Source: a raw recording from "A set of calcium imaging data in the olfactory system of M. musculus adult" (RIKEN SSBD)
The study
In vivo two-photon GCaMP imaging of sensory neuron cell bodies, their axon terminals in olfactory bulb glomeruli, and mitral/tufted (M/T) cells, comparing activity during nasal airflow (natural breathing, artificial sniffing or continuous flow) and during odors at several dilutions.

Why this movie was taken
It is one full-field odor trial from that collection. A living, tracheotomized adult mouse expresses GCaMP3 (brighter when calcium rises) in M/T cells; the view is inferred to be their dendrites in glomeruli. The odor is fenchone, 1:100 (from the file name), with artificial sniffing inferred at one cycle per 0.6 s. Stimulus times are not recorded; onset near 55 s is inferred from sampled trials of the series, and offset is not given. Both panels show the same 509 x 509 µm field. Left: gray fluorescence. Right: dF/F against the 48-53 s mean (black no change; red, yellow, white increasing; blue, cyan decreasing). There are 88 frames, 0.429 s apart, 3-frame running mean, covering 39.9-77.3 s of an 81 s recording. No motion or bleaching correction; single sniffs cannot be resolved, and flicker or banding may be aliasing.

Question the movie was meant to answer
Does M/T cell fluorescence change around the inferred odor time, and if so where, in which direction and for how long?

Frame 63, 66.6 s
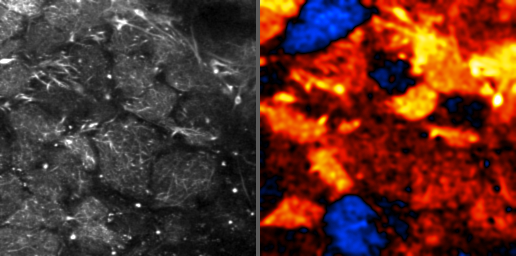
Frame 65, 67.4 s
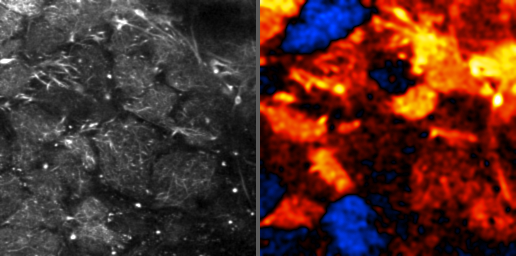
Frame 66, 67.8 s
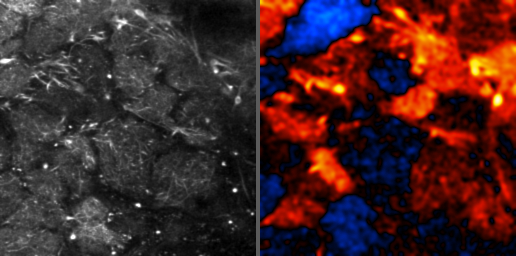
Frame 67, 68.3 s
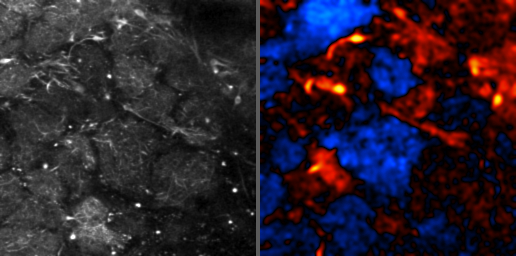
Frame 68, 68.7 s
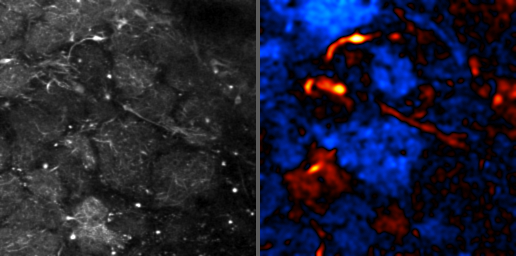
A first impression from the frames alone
Single cell switches on strongly at odor offset and stays bright until the movie ends. Seen: the cell is weakly raised late in the odor, brightens sharply at 67.8-69.1 s while most tufts lose calcium, and its body is still bright at 77.3 s after the arms have faded. Notes record the same in two other trials. Known: offset-excited cells are a small minority in this layer (PMC3578271). Inference: release from inhibition, rebound, or input from the neighbouring suppressed glomerulus. The rise begins about 65 s, before the apparent offset, and coincides with waning excitation elsewhere, so it may follow a falling inhibitory signal and not the odor edge itself. The long plateau would need continued firing or very slow clearance.

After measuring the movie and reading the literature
One smell-circuit cell lights up when odor ends
In one patch of mouse olfactory bulb, one small nerve cell stays nearly dark during an odor, lights up as its neighbours' odor response collapses, and is still bright eight seconds later, in 3 of 3 trials with the same odor; why it does so was not tested.

What is untested comes first. No available trial omits the odor, changes its length or uses another odor, and nothing identifies the cell or its firing. What follows concerns one cell in one field, in 3 of 3 fenchone trials.

While the odor is on, much of this patch of olfactory bulb brightens and a few glomeruli dim. Beside one dimmed glomerulus lies a slender cell that is hardly visible. As the odor response of its neighbours collapses, this cell and its long curved process light up, and the body is still bright when the movie ends.

Images shift by at most 0.35 pixel and static bright spots stay steady. The body centre clips in the display, but rim pixels that never clip still rise 1.8-fold over baseline. The movies are 3-frame averages, which can blur the step by about a frame but cannot create a plateau.

Odor-excited fibres cross the body. Separating them, with patterns taken only from the other two trials, puts the cell at -0.09, +0.04 and +0.06 of its final size during odor, below a fifth just before the step, and at half size at 68.1-68.25 s, within 0.25 s of the population's fall in each trial. The early ramp noted by the first reader is real but minor.

Eight seconds on, the body rim keeps 73-78% of its peak and the process 37-48%, a difference that survives background subtraction and, over similar ranges, matching for brightness. Indicator speed in general is a poor account: 0 of 18 odor-excited objects keep more than 30% of their signal by 70 s. Yet those are mostly fibres, chosen for strong odor signals, and one other oval object, already bright in odor, also fades slowly. Continued firing and slow calcium clearance cannot be told apart.

Release from odor-driven inhibition, or rebound, is the favoured cause. It is inference, and it is weakened by the cell dipping below baseline in only 1 of 3 trials. A valve or airflow change at odor end, or a fixed delay from onset, is not excluded. The process leads away from the dimmed glomerulus, so the proposal that this neighbour drives the cell is unsupported.

Offset-excited cells are already known: 3% of responding juxtaglomerular cells (PMC3578271), and glomerular post-odor activity lasts many seconds (PMC13066794). What remains new is the long body signal that outlasts its own process, in one cell. The source paper could not be found. This is a clean, repeatable case of a known kind.

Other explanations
1. Focus or movement: about 2%. Shift at most 0.35 px, static spots steady, body and process fade at different rates, 3 of 3 trials.
2. Fixed delay from odor onset or fixed clock time: about 10%. All trials have the same apparent odor length (about 12 s), so no direct test. Against: sharp step at the population fall in each trial; published OFF cells move with odor duration.
3. Valve, airflow or pressure change at odor end: about 10%. No blank trial; not excluded.
4. Slow GCaMP3 decay explaining the tail: about 10%. Against: 0 of 18 odor-excited objects keep over 30%. For: that set is mostly neurites; the second oval object fades slowly; high indicator load or calcium in a single body could slow decay.
5. Excitatory input arriving after odor, for example from an OFF glomerulus: about 15%. The lower-left region is also bright after offset, but nothing links it to the cell (trial residual correlation 0.20; three trials, weak test).
6. Averaging or display: excluded as cause. The 3-frame mean can smear the step by about one frame and blur its order; it cannot make an 8 s plateau. Clipping flattens only the body centre.

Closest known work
Nearest: PMC3578271 (opened). In vivo juxtaglomerular cells: 3% of responding cells are OFF and track offset when duration is varied; 4 of 7 inhibited cells rebound. Same: OFF excitation of a glomerular-layer cell. Differs: OFF called transient; no body-versus-process comparison in the passages read. What is left as new: a body signal lasting at least 8 s and outlasting its own process, in 1 cell.

PMC13066794 (opened in part): OFF responses of M/T glomerular dendrites in awake mice, persisting many seconds, suggested to arise from release of inhibition. Same idea and time scale; differs in using glomerular signals, not a single cell.

PMC4219419 (opened in part): no OFF responses in almost 1000 external tufted cell-odor pairs, occasional in mitral cells, rare in glomerular interneurons. Relevant only if this cell is an external tufted cell, which is not shown.

PMC6397952 (opened in part): M/T cells responding to concentration decreases, spikes per sniff; not a long plateau.

PMC8059884 (opened in part): prolonged glutamate signals after offset; not an OFF cell.

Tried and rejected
Box ROI on the body: mixed with odor-excited neurites and clipped; replaced by unclipped rim and template fits. Fits using the same trials as template were partly circular; redone leave-one-out with the same result. First far-arm ROI was empty; redone. Single odor-soma control was n=1; widened to 18 objects. Background-subtracted rim during odor reads -1.4, +8.1, +9.7 against peaks of 85-91: some crossing neurites or a small true rise remain in 2 of 3 trials. Body box falls from 75 to 63 units before odor in movie 9; the background-subtracted rim excess then is only 0.1-2.2. Half-rise times of other structures were meaningless because they were already high in odor. Order of cell rise and population fall: below time resolution.

